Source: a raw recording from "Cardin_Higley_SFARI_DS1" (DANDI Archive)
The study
MeCP2 regulates gene expression; its loss causes Rett syndrome and its excess MECP2 duplication syndrome. Large-scale neocortical activity was imaged in awake, head-fixed control, MeCP2 knock-down and MeCP2 overexpression mice.

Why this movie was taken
It is one recording of many, not chosen for what it shows, from female mouse 'silver' (CRISPR MeCP2 knock-down). Widefield view of the dorsal neocortex, both hemispheres; GCaMP brightens with pooled activity of many cells, corrected for blood-flow effects by the authors. Left: fluorescence. Right: dF/F against each pixel's clip mean, -2.0% (black) to +2.8% (white), smoothed. Midline and rear-vein changes are likely residual blood signal; mottling is noise. 200 frames, 0 to 59.7 s, about 0.3 s apart, each averaging 3 raw frames; every 4th image line used, enlarged by interpolation. No motion or bleaching correction was added. Spatial scale not recorded; the picture may be rotated or mirrored. No stimulus is listed. Wheel speed (2 s means): 0 at first, running at varying speed from about 2 to 40 s with a near-stop at 22-24 s, 0 from 40 to 56 s, then running again. Face movement was also recorded: mostly higher while running, lower from 40 to 56 s.

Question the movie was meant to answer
How does calcium signal vary over time and across the dorsal cortex, and does it relate to running or face movement?

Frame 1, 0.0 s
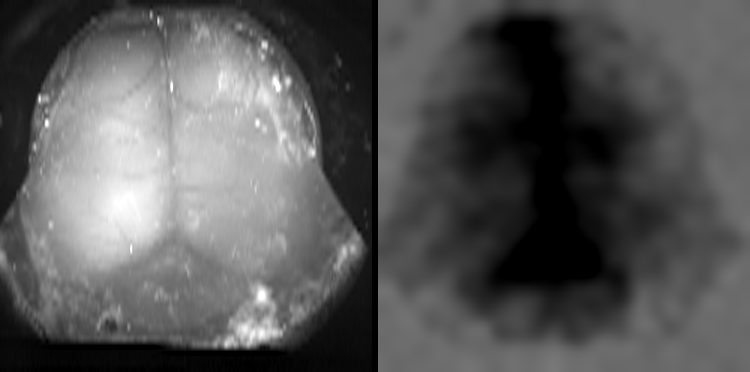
The dorsal neocortex of an awake mouse lies exposed here, its two hemispheres split by the midline sinus and bounded behind by the rear veins, with frontal and motor areas toward the nose, somatosensory areas more lateral, and visual and retrosplenial areas at the back. When cortical neurons fire, calcium enters through voltage-gated channels and binds GCaMP, so each patch reports the pooled activity of many cell bodies, dendrites and axons, smoothed over a fraction of a second. Thalamic input, long-range and callosal connections normally coordinate these areas, while acetylcholine and noradrenaline shift them all with arousal; in other mice, running usually raises widefield signal broadly. The recording asks whether that coupling is present in an animal with reduced MeCP2, though one knock-down mouse without a control cannot show what the loss changes.

The mouse is now still, and both hemispheres sit below their average for the minute, most clearly in roughly matching patches beside the midline in the front-central cortex. Low arousal before running probably contributes. The deepest deficit follows the midline and rear veins, so it is likely residual blood signal. The brighter baseline of one hemisphere probably reflects GCaMP expression or window clarity, since dF/F is low on both sides.

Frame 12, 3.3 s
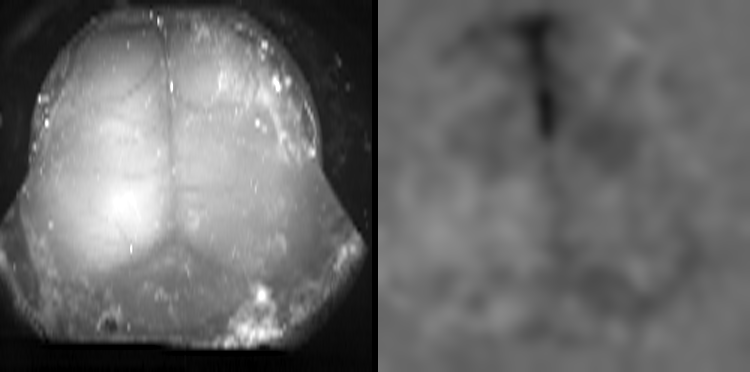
The cortex makes an abrupt, nearly global transition out of its low state. Until 3.0 s both hemispheres stay below their average, by about 1.2% in front-central cortex, with a brief deeper dip at 0.6 s. By 3.3 s most of both hemispheres has risen to about the clip average, and posterior areas of the hemisphere with the brighter baseline slightly exceed it. Running begins some time in the 2 to 4 s window, so the rise fits a locomotion-linked increase in arousal, probably through cholinergic and noradrenergic input acting with thalamic drive to depolarise neurons across many areas. In other mice these axons become active before walking starts (PMC10238096), but the 2 s wheel averages prevent an exact lag being read here.

The patches beside the midline in the front-central cortex remain slightly low on both sides, so recovery is not uniform. The rear deficit vanishes with the cortical rise, so some of it may be retrosplenial activity as well as blood signal. The change takes about 0.6 s or less, fast for a purely vascular response, but in other mice even calcium-insensitive GFP brightens by about 1% at running onset because blood content changes (PMC12119086), so part of this rise may not be firing.

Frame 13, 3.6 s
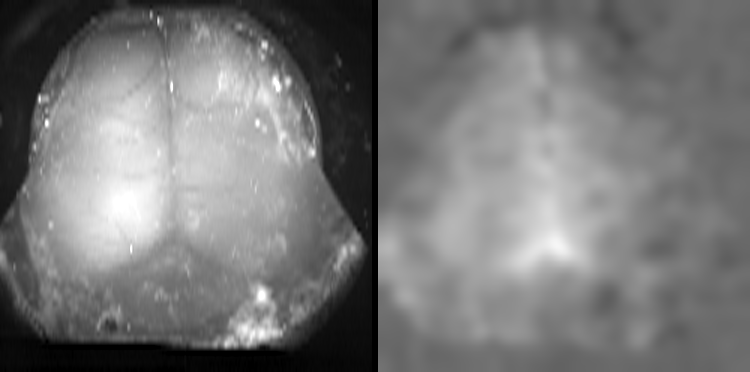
The cortex now goes past its average into an active state, about 0.3 s after reaching it. Medial cortex of both hemispheres rises together, and the front-central patches that lagged at 3.3 s catch up, leaving only faint dips. Such bilateral recruitment so soon after running begins fits a shared drive, probably arousal-related neuromodulation plus thalamic and callosal input, rather than one area activating alone. The gain is graded: it is strongest toward the rear midline, where retrosplenial cortex lies, and weak in the lateral cortex of the dimmer hemisphere, which may partly reflect poorer signal there.

The brightest part, a forked peak, follows the junction of the midline sinus and rear veins, so it cannot be read as retrosplenial firing alone. The dark streak along the front midline also nearly vanishes in one frame, suggesting that residual blood signal or brain movement contributes. The broader rise away from these vessels is better evidence for neuronal calcium entry.

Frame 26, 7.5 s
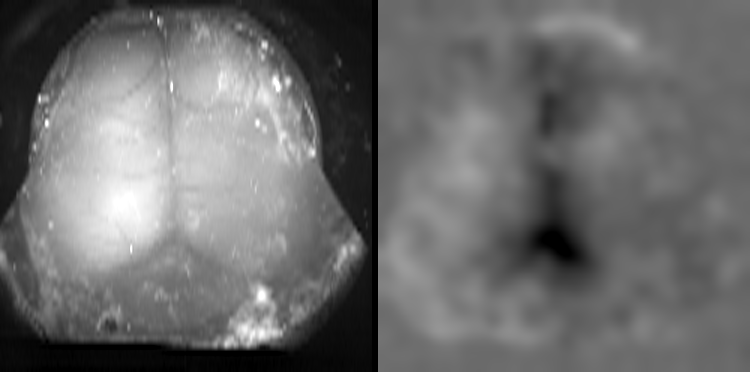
The cortex's activation at running onset peaks and then shrinks as the mouse slows, so its size may follow how vigorously the animal runs and not only whether it runs. Front-central cortex of both hemispheres peaks at about 1.9% above the clip average near 4.8 s, while wheel speed averages 36 cm/s. It then falls to about 0.4% by 6.6 s, in a window averaging 16 cm/s, recovers briefly at 6.9 s and is only slightly raised at 7.5 s. A brief arousal surge followed by inhibition and adaptation could add to this shape: in other mice, widespread activation at spontaneous walking onset diminishes in steady walking (PMC10120783). At the peak the signal spreads from the rear midline well beyond the veins, so retrosplenial neurons probably contribute.

By 5.4 s the strongest signal narrows to the sinus and rear veins. The rear junction swings below average by 6.0 s while the front midline is still high, nearly recovers at 6.6 to 6.9 s, and both are low at 7.5 s. The vessels keep their outlines in place as their brightness swings, so changing blood content or imperfect blood correction is more likely than the brain sliding under the window; the bright rim at the front window edge leaves room for an up-and-down displacement. Lateral cortex stays slightly above average at 7.5 s in the brighter hemisphere, so the midline darkening is not cortex-wide silencing.

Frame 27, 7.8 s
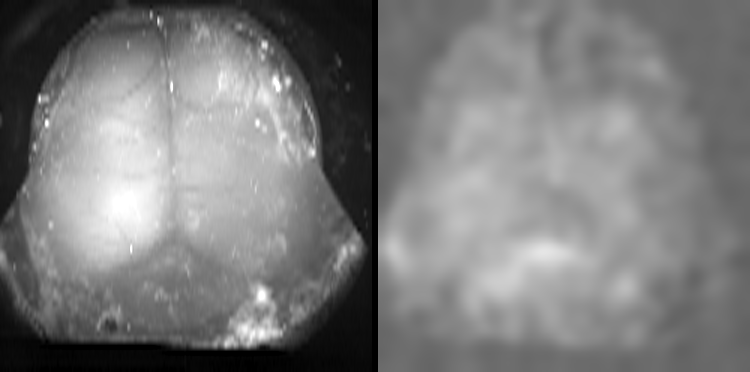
Both hemispheres return to a modest, fairly even activity above average while the mouse keeps running, so the decline after the onset peak was not a lasting return to baseline. The rise, about 0.8 to 0.9% in front-central areas within 0.3 s, includes lateral cortex on both sides, away from the large vessels, which fits a renewed shared drive, probably from fluctuating arousal or thalamic and callosal input. Tissue behind the rear veins brightens by nearly as much, though, so part of it may not be neocortical firing.

The midline and rear junction are a different matter. The junction goes from the darkest spot to the brightest in about 0.3 s, a swing of more than 3%, while the bright rim at the front window edge fades in the same step. Active relaxation of dilated vessels would not normally be that fast, but the veins do not shift sideways by a measurable amount either, so the brain sliding under the window cannot explain it. A sudden pressure change that empties the sinus, an up-and-down brain displacement, or imperfect blood correction remain possible. Retrosplenial neurons may add to the bright band, but its vein-like shape cannot show this.

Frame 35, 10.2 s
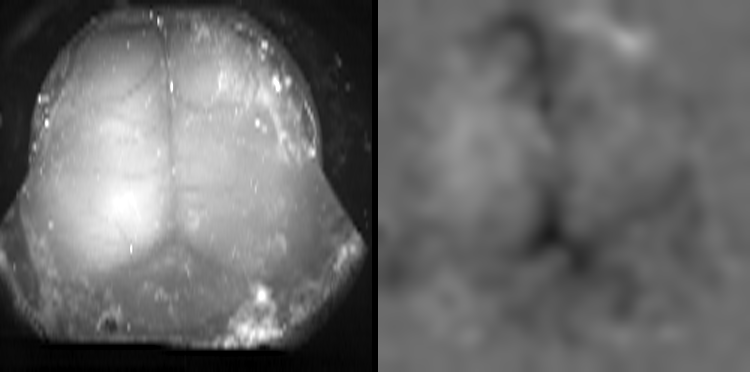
The second, smaller cortical activation fades within about 2 s, and unevenly. Posterior cortex falls first, to about 0.3% above average by 9.0 s, while roughly matching front-central areas beside the midline, probably motor and neighbouring somatosensory cortex, stay about 0.9% above average to 9.6 s, during a window in which the mouse averages 25 cm/s. Callosal and thalamic input could keep these two sides active together. By 9.9 s most cortex is near average, and at 10.2 s a slight elevation persists mainly in the brighter hemisphere, which may reflect better signal there. This last fall comes as the wheel slows to an average of 11 cm/s from 10 s, so a weaker locomotor or arousal drive is a likely cause.

The vessels repeat their sequence from 6.0 to 7.5 s: the rear junction darkens while the front midline brightens, the junction nearly recovers, then both darken as the front rim brightens. The recurrence points to a repeated mechanical or venous event, such as pressure changes that fill and empty the sinus or press the brain towards the window, but the veins do not slide sideways. The midline darkening therefore does not establish retrosplenial silencing.

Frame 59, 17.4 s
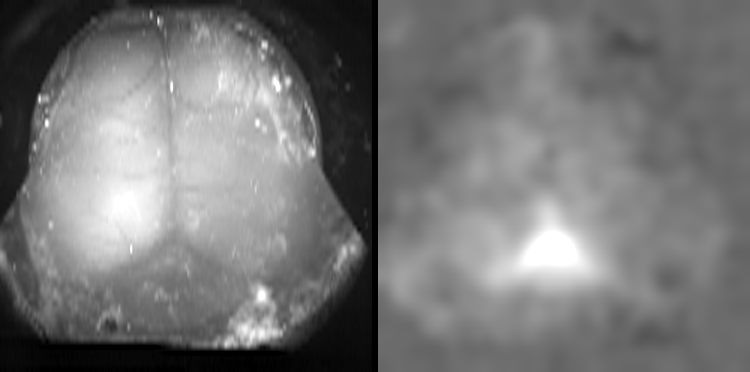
The cortex swings twice from modest bilateral activity into a low and back while the mouse runs, and these swings broadly follow running speed. Both hemispheres are raised at 10.8 to 11.4 s, then fall below average at 12.0 to 12.3 s, by about 0.5 to 0.8% in front-central cortex and more in the dimmer hemisphere. They rebound at 12.9 s and are raised again at 14.1 to 14.7 s, when wheel speed averages 26 cm/s. A deeper low follows from 15.9 to 16.8 s, reaching about -1.1% in front-central and posterior cortex of both hemispheres at 16.5 s with lateral cortex included, as the mouse slows to an average of 9 cm/s. By 17.4 s medial and posterior cortex is raised again. Withdrawal and return of a shared arousal, thalamic or motor drive as running effort changes could do this, but blood volume could add to so broad a swing.

Near the vessels, the rear junction falls almost to the display floor in both lows and becomes intensely bright at 17.4 s, while at 14.1 to 15.0 s the front midline is bright as the junction darkens. The bright wedge fills the fork between the rear veins, largely at or behind the neocortical margin, so it is poor evidence for retrosplenial firing.

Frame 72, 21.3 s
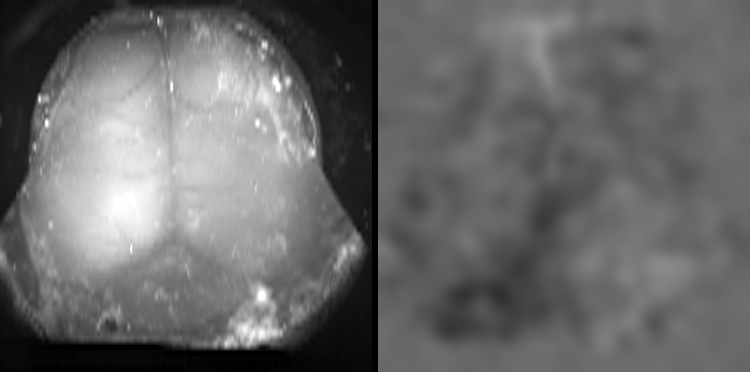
The cortex makes one more short bilateral activation as the mouse runs fast, then drops back to about its average as it slows. Both hemispheres are near average at 18.0 s, recover by 18.6 s and peak at 18.9 to 19.2 s, at about 1.2% in front-central and up to 2% in posterior medial cortex, while lateral areas stay nearer average. Wheel speed averages 31 cm/s from 18 to 20 s, then 11 cm/s, so the matched rise and fall fit an arousal or thalamic drive that scales with running effort, although 2 s averages cannot show which leads. The gradient toward the sinus means blood signal could contribute. By 20.1 s the activation is nearly gone, with the brighter hemisphere slightly low soon after.

At 19.2 s the front midline and rear junction brighten together, whereas they had previously often changed in opposition, so one repeating vascular or mechanical event cannot explain everything. Bright window edges at 20.1 s leave brain displacement possible. The one-sided low at 21.3 s runs along the sinus and is deepest behind the rear vein, outside the neocortex, so it is poor evidence that one hemisphere's visual cortex fell silent.

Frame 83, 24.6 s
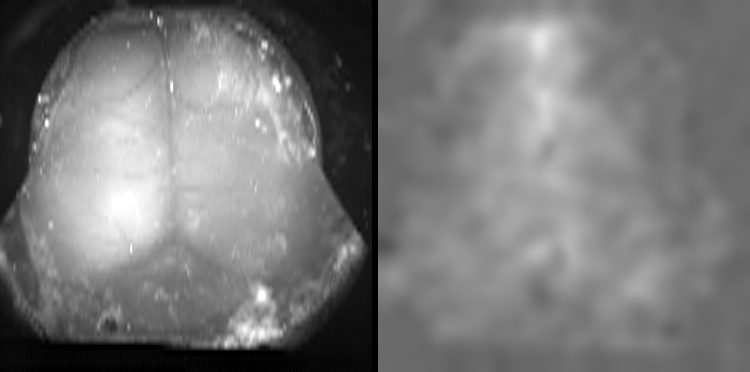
The cortex drops below its average twice during the near-stop, then rises on both sides at about the time running resumes. At 22.5 s the low is deepest along the sinus and in posterior cortex of the brighter hemisphere. By 23.4 s it is more symmetrical and centred on front-central, probably motor, cortex, recalling the still period at the start. Reduced arousal drive as the mouse slows could explain this, but the signal jumps back to average or above at 22.8 s between the lows, so rest does not hold the cortex down.

From 24.0 to 24.6 s medial cortex of both hemispheres stays raised, as at the first running onset though weaker, which fits returning arousal and thalamic input. The peak moves from the rear junction to the front midline, so blood signal or brain movement probably shapes it.

A small lateral patch in the dimmer hemisphere, probably somatosensory, stays raised at 22.5 and 22.8 s while the midline reverses. Local activity is possible, but it has no clear partner opposite.

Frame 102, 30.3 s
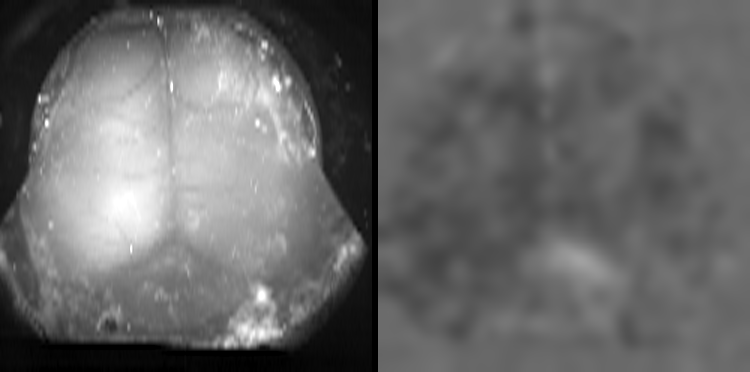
After running resumes, the cortex enters a bilateral activation that lasts longer than the one at first onset, matching some six seconds of fast running at 25 to 30 cm/s. Medial and posterior areas of both hemispheres are raised at 25.5 s. By 26.4 s posterior cortex has weakened, while matching front-central patches, probably motor and neighbouring somatosensory cortex, stay about 1.3% high. Their position off the sinus favours neuronal firing, perhaps linked by callosal and thalamic input. A broader rise follows at 27.6 to 28.5 s, so the drive is renewed rather than constant.

Front-central cortex is still about 0.8% above average at 29.4 s, when lateral cortex has already fallen back. Both hemispheres are near average by 30.0 s and slightly low at 30.3 s, lateral cortex included, as the mouse slows to an average of 16 cm/s. A weaker arousal or locomotor drive could cause this, as could delayed blood-volume increase left by imperfect correction.

The front midline stays bright from 25.5 to 29.7 s, unlike its earlier rapid reversals, which suggests a slower change in sinus blood content or a sustained displacement of the brain towards or away from the window. The junction remains bright at 30.3 s as cortex falls, so it does not track cortical activity at that moment.

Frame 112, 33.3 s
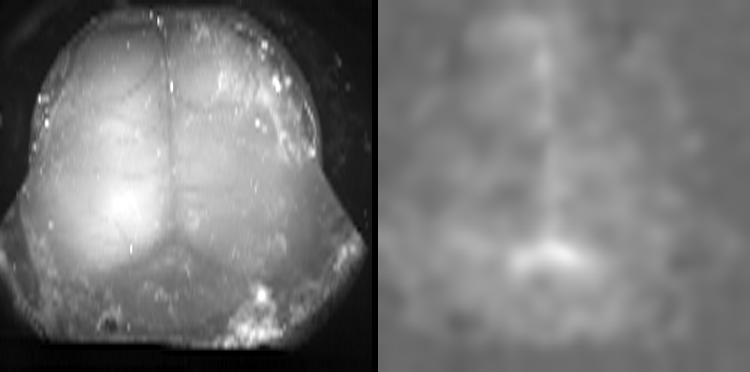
The cortex makes its deepest excursion since running began, falling well below average on both sides and rebounding above it within about a second, in a slower part of the run averaging 13 to 16 cm/s. The 30.3 s low first deepens at 30.6 s, mainly in the brighter hemisphere, and recovers to about average or slightly above by 31.2 s. Cortex then drops between 31.8 and 32.4 s, lateral areas included, to about -1.4% in the front-central cortex of the brighter hemisphere and -1.1% in the other. By 32.7 s lateral and posterior cortex is recovering slightly, while front-central, probably motor, cortex beside the midline stays low on both sides. By 33.3 s both hemispheres are modestly raised.

A brief withdrawal of shared thalamic or arousal drive, then its return, could explain this; the 2 s wheel averages could hide a short pause in running. The front-central low resembles those at the start and at 23.4 s, so this pattern does not need a long rest.

The front midline jumps by about 1.8% together with cortex at 33.0 s, and the junction with it, so imperfect blood correction or a pressure-related change in the sinus probably exaggerates the swing. The junction's flash at 31.2 s far exceeds the cortical change and remains poor evidence for retrosplenial firing.

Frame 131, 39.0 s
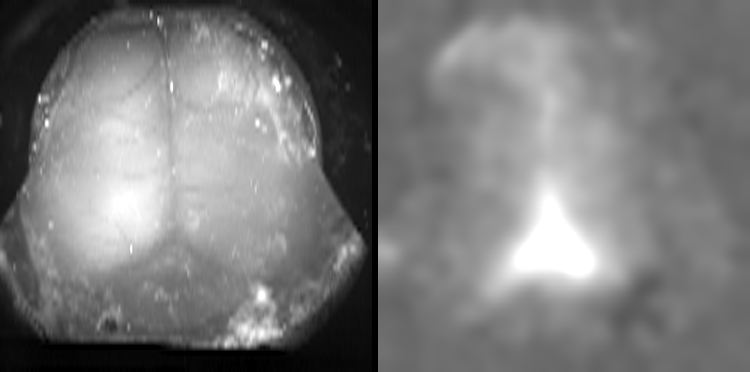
The cortex goes through another cycle of waning and renewed activity as the last part of the run unfolds, so its drive keeps fluctuating during locomotion. The modest bilateral activation dips at 33.9 s, returns to about 0.7% at 34.5 s, then fades, and by 36.0 s front-central cortex is at average and posterior cortex slightly low on both sides. At 37.2 s frontal and central areas have recovered while posterior cortex still lags, the reverse of 32.7 s, so recovery has no fixed direction. By 37.5 s both hemispheres are raised, front-central cortex by about 1.3% and posterior cortex by about 1%, which fits renewed arousal drive with thalamic and callosal input. Wheel speed is highest, 32 cm/s, at 34 to 36 s, so this cycle follows speed only loosely.

Front-central activity is still about 1% at 39.0 s, while the rear junction climbs beyond the display range, as it nearly did at 37.5 s. Its wedge spans the sinus, vein fork and adjacent medial cortex, so retrosplenial firing may contribute, but a change in sinus blood content, perhaps as the mouse slows, more probably dominates. The one-sided bright front rim leaves some brain displacement possible.

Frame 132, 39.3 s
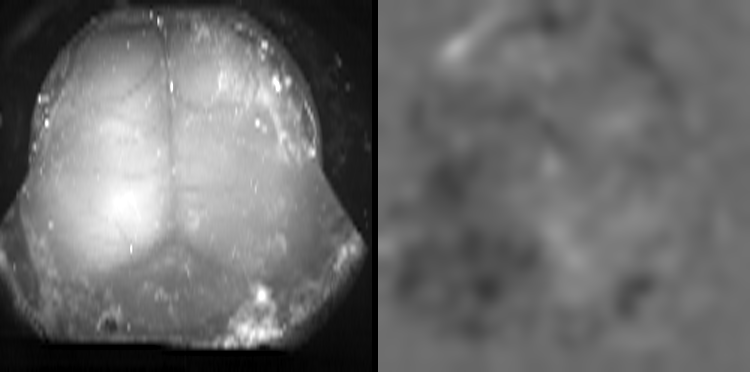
The cortex loses what remained of its late-run activation within about 0.3 s, as running nears its end at 40 s. Front-central and medial areas drop by roughly 1% to about average, while posterior and lateral cortex of the brighter hemisphere falls slightly below it and the opposite hemisphere stays near or just above average. Arousal and thalamic drive may be waning as the mouse slows, but a shared drive should lower both sides, and the low patches continue behind the rear vein, outside the neocortex. They are therefore weak evidence that one visual area fell quiet.

The rear junction drops from beyond the display range to slightly above average in this single step, leaving only a faint streak. Pooled calcium and GCaMP signals usually decay more gradually, so part of this fall, and perhaps of the cortical fall with it, is probably not neuronal. The veins stay in place, so the brain did not slide sideways; sudden filling of the sinus, an up-and-down displacement or imperfect blood correction are more likely. The front rim, still bright on one side, suggests the tissue has not fully settled.

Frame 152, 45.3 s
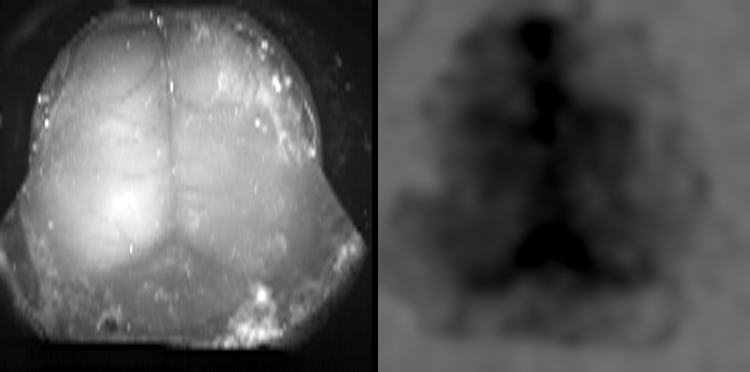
The cortex settles into a lower state as the mouse stops running at about 40 s and its face movement declines. Both hemispheres are below average from 39.6 s, and from 40.8 s matching front-central areas beside the midline, probably motor and neighbouring somatosensory cortex, stand out as low, reaching about -1.5% at 42.0 s, easing briefly at 42.6 s and then staying low while posterior cortex fluctuates. At 45.3 s the low deepens and covers most of both hemispheres. Less cholinergic and noradrenergic drive, with weaker thalamic input, could reduce firing this way. The paired front-central low lies off the sinus and lasts several seconds, as in the first still period, so it does favour rest, although brief lows also occur during running.

The rear junction is bright from 39.9 to 41.4 s, dark at 42.9 to 43.5 s, back to slightly below average at 44.1 to 44.4 s and very dark at 45.0 to 45.3 s. Because these swings continue with the wheel still, running cannot be their only cause; posture shifts, breathing or venous volume may contribute. They probably exaggerate the medial and retrosplenial low, and the tissue darkening behind the veins shows that part of the drop is not neocortical.

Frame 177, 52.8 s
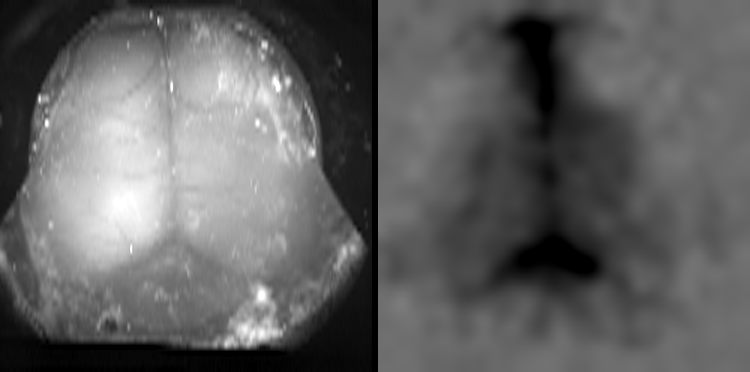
The cortex holds its lower state throughout this still stretch, unlike the brief lows during running, which supports a link to rest, probably through reduced neuromodulatory and thalamic drive. The drop at 45.3 s deepens to about -1.7% in front-central cortex at 45.9 s, nearly as low as the first still period. By 46.5 s posterior and lateral cortex has eased, leaving matching low patches in front-central, probably motor and somatosensory, cortex. They stand out when the rear junction has partly recovered, so spread of that venous signal cannot easily explain them and reduced neuronal calcium entry is more likely. The patches then fluctuate between about -0.7 and -1.4% within a second or so and by 51.6 s are clearer in the dimmer hemisphere, while lateral cortex lies near average. The low level is not simply bleaching, since the first still period was low too.

The front midline stays dark throughout, fitting a resting level of sinus blood content. The junction fades only partly and is very dark at 50.4 and 52.8 s. At 50.4 s front-central cortex dips with it, but at 52.8 s that cortex has just recovered from a dip while the junction stays dark, so the junction level says little about retrosplenial firing.

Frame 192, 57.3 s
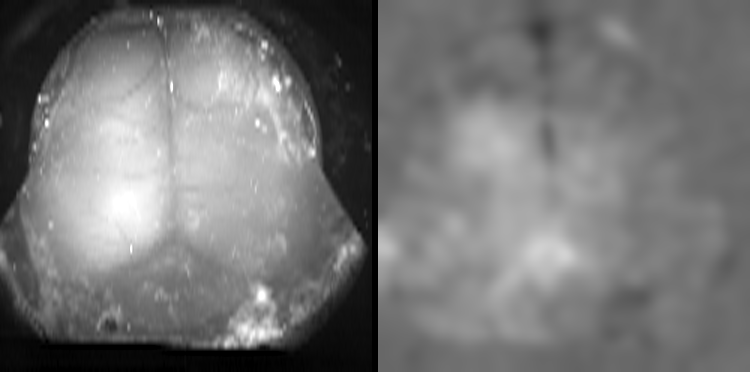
The cortex drops twice more to a strong resting low, then climbs above average as the mouse starts running again in the 56 to 58 s window. At 54.3 s and again at 55.5 s paired front-central, probably motor and somatosensory, areas fall to about -1.5%, with posterior cortex near -1.2% and partial recoveries between, so the cortex is still fluctuating at rest until then. The sustained climb starts only after about 56.1 s: front-central areas are at -0.6% at 56.4 s, near average at 56.7 s and raised on both sides at 57.3 s. A second rise at running onset strengthens the link to arousal, probably neuromodulatory and thalamic drive. In other mice cholinergic and noradrenergic axons become active before walking (PMC10238096), but 2 s wheel averages leave the order uncertain here.

The brighter hemisphere's front-central area leads and rises most, to about 1.3% against 0.6%, off the sinus, so local motor or sensory firing is plausible, although better signal there may contribute. The rear junction is still very dark at 56.7 s when that cortex is already above average, which favours a neuronal rise. It then brightens by about 3% within 0.3 s along with tissue behind the veins, so blood signal probably inflates the medial gain at 57.3 s.

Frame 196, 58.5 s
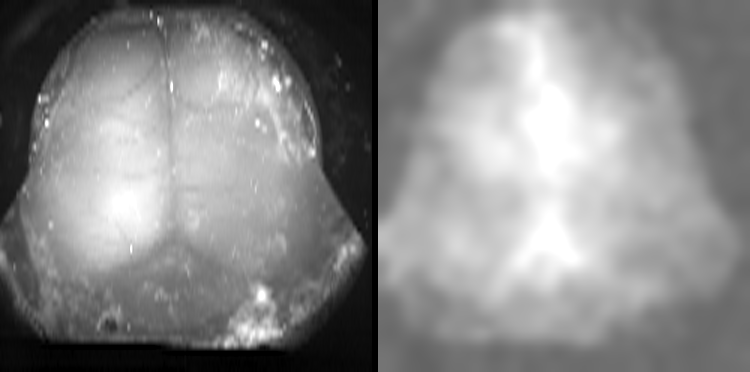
The cortex builds its second running-onset activation into the strongest front-central rise in the recording so far, about 2.4% on both sides by 58.5 s against 1.9% at the first onset. Running resumes within the 56 to 58 s window and wheel speed averages 31 cm/s from 58 s, so the growth accompanies acceleration, though the delay cannot be measured from 2 s averages. At 57.6 s both hemispheres are raised while the front midline shows a thin dark streak and the rear junction no longer stands out from the cortex. This early rise, including front-central and posterior areas of the brighter hemisphere, is therefore the better evidence for neuronal calcium entry, probably driven by neuromodulatory and thalamic input. The rise broadens at 57.9 s, eases slightly, then surges at 58.5 s. Front-central areas that were low on both sides at rest are now both equally high, so the one-sided lead at 57.3 s probably reflected timing or signal quality.

The junction flares, shrinks and flares again, and by 58.5 s the whole sinus is bright along with tissue behind the veins. Residual blood signal probably inflates this medial peak, though retrosplenial and medial motor firing may contribute.

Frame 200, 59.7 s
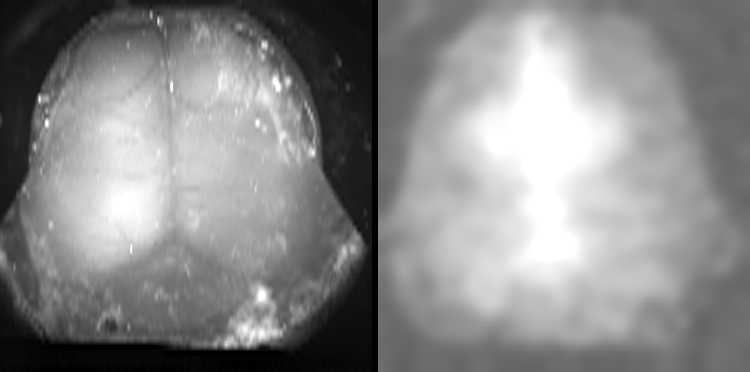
The cortex keeps building its second running-onset activation, more slowly now, to the end of the clip, while the mouse runs at an average of 31 cm/s. Front-central areas of both hemispheres, probably motor and neighbouring somatosensory cortex, pass 2.5% above average at 58.8 s and hold 2.5 to 2.7% to 59.7 s, with parts beyond the display range on both sides. Posterior medial cortex stays near 2% and brightens further along the midline at 59.1 and 59.4 s. Lateral cortex is raised about half as much as front-central cortex, yet this is its highest level in the recording, so the activation is nearly global with a front-central focus. The front-central areas are the ones that stayed lowest at rest, so their reversal, well off the sinus, fits arousal-related neuromodulation plus thalamic and callosal input, perhaps with motor activity. The response is larger than at the first onset, although running then was at least as fast.

The bright rear junction expands until 59.4 s, then shrinks by 59.7 s while front-central cortex stays high. That separation suggests residual blood signal on top of any retrosplenial firing, and the sinus probably still inflates the medial peak. The recording stops before showing whether this activation decays like the first, and two onsets in one knock-down mouse cannot reveal an effect of MeCP2.

